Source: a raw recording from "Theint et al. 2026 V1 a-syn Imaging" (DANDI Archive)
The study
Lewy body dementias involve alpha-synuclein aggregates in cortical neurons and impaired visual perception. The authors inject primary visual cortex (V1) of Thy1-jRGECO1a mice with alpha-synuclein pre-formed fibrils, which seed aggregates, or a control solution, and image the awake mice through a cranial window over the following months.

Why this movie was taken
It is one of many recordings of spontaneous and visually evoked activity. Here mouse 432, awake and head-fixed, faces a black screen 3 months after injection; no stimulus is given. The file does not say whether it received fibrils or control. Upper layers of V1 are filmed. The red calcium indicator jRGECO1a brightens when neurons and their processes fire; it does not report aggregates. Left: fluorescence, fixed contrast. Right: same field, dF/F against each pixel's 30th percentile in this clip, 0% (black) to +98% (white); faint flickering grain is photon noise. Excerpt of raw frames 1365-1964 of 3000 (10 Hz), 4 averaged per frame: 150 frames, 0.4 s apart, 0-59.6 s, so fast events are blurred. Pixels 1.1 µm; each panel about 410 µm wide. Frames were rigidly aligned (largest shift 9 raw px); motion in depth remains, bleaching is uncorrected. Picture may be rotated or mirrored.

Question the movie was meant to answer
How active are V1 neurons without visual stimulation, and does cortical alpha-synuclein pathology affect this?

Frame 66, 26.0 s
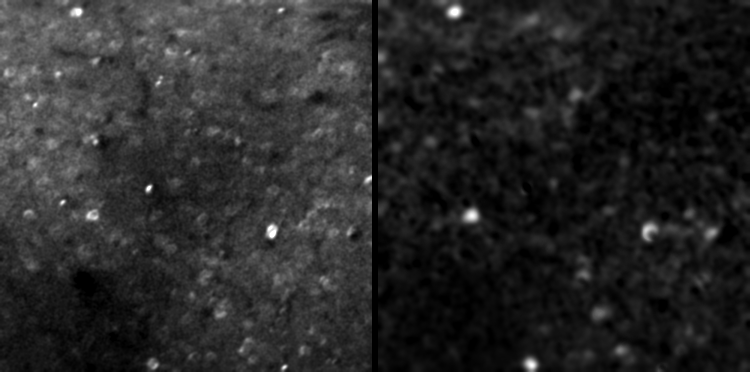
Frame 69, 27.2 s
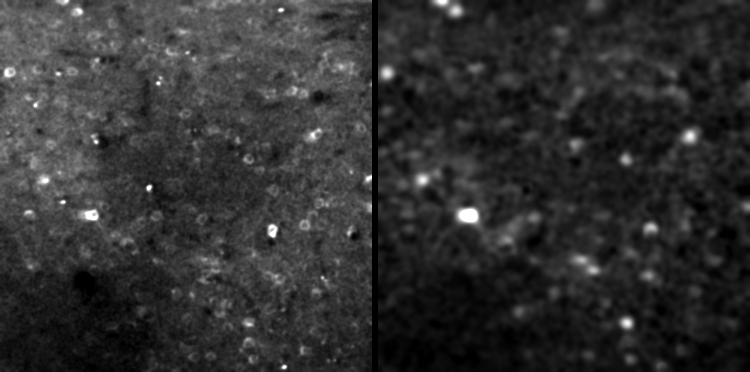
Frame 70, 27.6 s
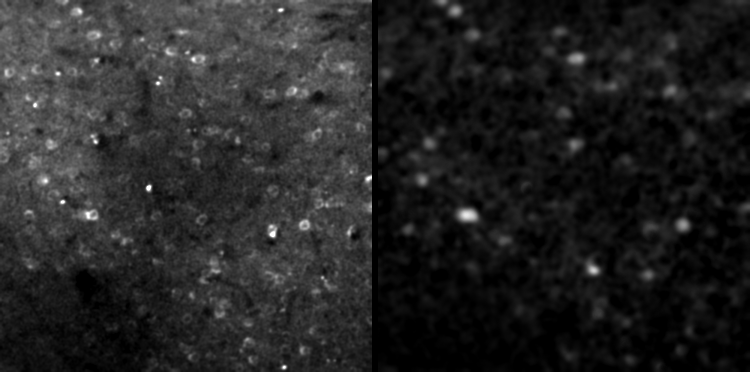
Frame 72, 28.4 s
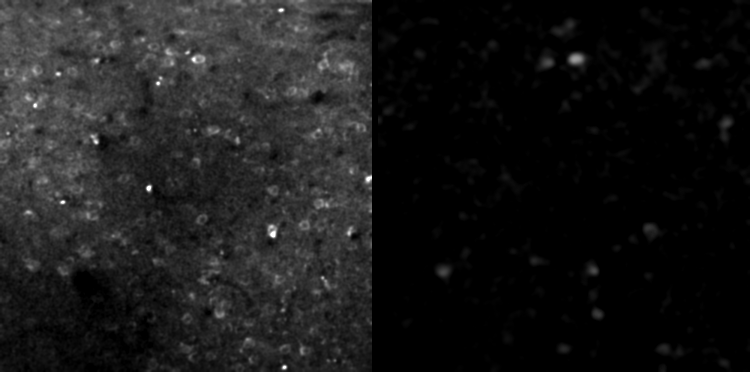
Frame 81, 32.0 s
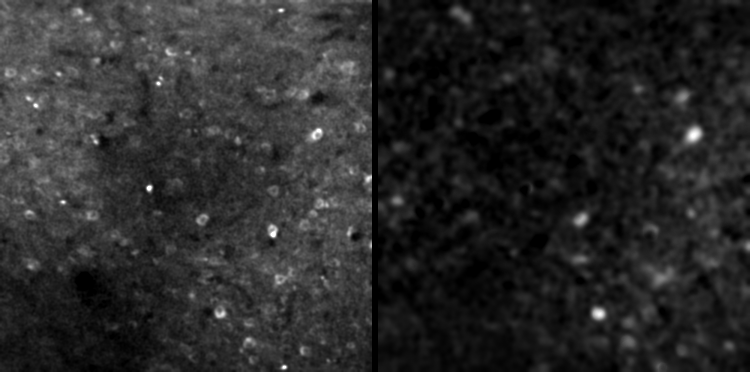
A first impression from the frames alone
The two largest shared episodes each come about 1 s after tissue movement ends. Seen: the two strongest neuropil rises (about 15% each, 27.2 and 42.0 s) both follow a stretch of tissue shift after a short dip (about 4% neuropil at 26.8 s; few clear cells at 41.2 s), and outlines are sharp at both peaks. Established: arousal and movement change the state of V1. Inference: this could be an offset or rebound response when movement stops, not a response to moving itself. The notes treat movement mainly as a nuisance and do not link these two peaks. Against it: only two cases, residual depth change is possible, and the 9.6 and 24.4 s episodes have no obvious preceding movement.

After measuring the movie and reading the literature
Visual cortex is brightest during tissue movement
In one mouse facing a black screen, the two strongest waves of shared visual-cortex activity came late in or just after tissue movement, but in all 5 of 5 movies with detected movement the average activity was higher during it than in the next two seconds, so a special response to stopping is not supported.

The test that would settle this could not be run: no running, pupil or video trace is described in the record, and raw shifts over all 3000 frames are not available. The question is whether mouse visual cortex gives a shared burst when the animal stops moving.

The two brightenings are real. At 27.2 and 42.0 s the field rose 14.5 and 13.9%, the largest values of the clip, in 9 of 9 sectors, with 27 and 37 bright blobs against a median of 4 (17). Images were sharp (9). Six static spots did not brighten on average, though one rose as much as the field at 27.2 s (17).

The timing claim holds for one clear case. A third peak, 13.4%, lies at 37.6 s in the most smeared frame, and the field was already up during the first shift (17). At 42.0 s smear had ended but depth was still mid-return (32). The chance of both top peaks following offsets is 2-3%, computed after the fact, and the match fails if the second offset is put at 42.0 s (32).

In 6 of 6 movies the movement index and brightness correlate best at zero lag, r 0.48-0.64 (12). In 5 of 5 movies with bouts (11 bouts) mean brightness is higher during them than in the next 2 s: pooled 7.25 and 3.51%, against 3.95% before and 1.89% elsewhere (p<0.0002 during, 0.065 after; 22). Several results lean the other way. The after-mean is above elsewhere in 5 of 5 movies. In the main movie it exceeds the before-mean. In 5 of 11 uncorrected bouts the highest value comes after, and peaks after offsets number 5 against about 3 by chance (12, 22). Activity itself lowers the template match, so the rise during bouts is probably inflated. The four frames marked by static-spot smear, all from one bout, were all bright (32).

The best reading, about 65%, is burst-like spontaneous activity that is higher around movement. Co-occurrence with image displacement is seen; body movement and arousal as causes are inferred. Alignment, averaging and the 60 s excerpt limit timing to about 0.4 s and the sample to two bouts, and could distort the apparent delay.

This is ordinary. Fidgets are followed by shared activity across visual cortex (PMC9512619), and V1 depolarises, then hyperpolarises, with locomotion (PMC5883328, 26). Pyramidal effects of running in darkness are reported as small (PMC5946730, 28; PMC5030095, 25), which counsels caution. Astrocyte calcium and pupil peak near movement offset (PMC10089924, 29). Nothing new is established beyond these. The source paper could not be opened (14), and the injection group is unknown, so nothing here bears on alpha-synuclein.

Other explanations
1. True movement-offset or rebound response (about 8%). For: the two highest field-mean peaks, chance 0.02-0.03 (32); 5 of 11 bouts with a higher peak after than during (12); a +1.2 s bump of 6.0% (SEM 1.8) in the 8-bout offset-aligned mean, not tested separately (22). Against: an equal peak in mid-movement (17); after-mean not above before-mean when pooled; aligned mean falls from 7.1% at the last movement frame to 4.1 and 1.7% (22).
2. Artefact of depth change, smear, or bout detection driven by activity (about 12%). For: 42.0 s lies in the return of depth; between 42.0 and 42.4 s the index moves by about a quarter of its return while brightness falls from 13.9 to 4.5%. Against: sharp frames, many separate cells bright, static spots unchanged on average; at 27.2-27.6 s brightness falls from 14.5 to 6.2% with the index almost still (-0.112, -0.119) (17, 32). At 37.6 s smear confounds the neuropil median; the field mean, less affected by smear, still rose 13.4%.
3. Coincidence with shared events unrelated to movement (about 15%). For: peaks at 9.6, 24.4 and 32.0 s (7.4-9.2%) lie outside counted bouts, though 32.0 s has a small dip in the match (9, 17). Against: the lag-0 coupling in 6 of 6 movies, if it is not contamination.
4. Alpha-synuclein pathology: not testable, injection group unknown.
5. Haemodynamic change: about 1% for V1 GFP at locomotion onset (PMC12119086), another fluorophore, smaller than these rises.

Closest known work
Nearest: PMC9512619 (opened, 37, 39): fidgets in head-fixed mice; about 47% of visual-cortex neurons active, phasic or depressed afterwards, with global events across the field. Same: brief movement with shared visual-cortex activity. Differs: fidgets scored on video and aligned to onset, and little added image movement. Left as new here: nothing established; only an untested offset timing.
PMC5883328 (opened, 26): V1 depolarises at locomotion onset, then often hyperpolarises; voltage imaging, measured running; no offset rebound in the passages read.
PMC5946730 (opened, 28, 33): in darkness, little overall locomotion effect on pyramidal baseline; warns that uncorrected out-of-focus fluorescence gives an artefactual negative running correlation. Here the coupling is positive and uncorrected.
PMC5030095 (opened, 25): excitatory neurons largely non-responsive to locomotion in darkness. This goes against a simple running account.
PMC10089924 (opened, 29, 34): neuronal and astrocyte calcium co-vary with movement and pupil; astrocyte calcium and pupil peak around movement offset; average neuronal and astrocyte calcium correlate best at zero shift.
PMC5383702 (opened, 35): V1 layer 5 population calcium precedes locomotion in freely moving mice.
PMC8643497 (opened, 30): whisking-related activity in alpha-synuclein mice, somatosensory cortex.
PMC12119086 (opened, 38): haemodynamic two-photon changes at locomotion onset.
PMC7318612 (abstract only, 16): z-motion correction.
PMC4425590 could not be opened (27).

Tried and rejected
Neuropil-mask trace, whole-field mean and median, 3x3 sectors: agree on 27.2 and 42.0 s and differ on whether 37.6 s ranks first or third (9, 17). Static spots as movement marker find only the worst smears (32). A first spot script failed on array size (11), fixed in 17. Both bout detections close the second bout at 42.0 s, so that peak counts as 'during' (12, 22); the spot marker ends at 40.4 s (32). This choice raises the 'during' mean. In rec_16235953 no bout passes the stricter criterion, and its one uncorrected bout is a single frame that is also its brightest, as contamination would give (12, 22). Rec_16236094 has only isolated frames at the clip start; the 58.8 s bout of rec_16236263 has two frames after it.
Processing: rigid alignment removes the main in-plane shift, so my index sees only residual smear and depth change; averaging 4 frames blurs both events and offsets to 0.4 s. A 60 s excerpt of a 300 s recording gives two bouts. These could create or shift the apparent 1 s delay, but would not by themselves make many cells bright in sharp frames.

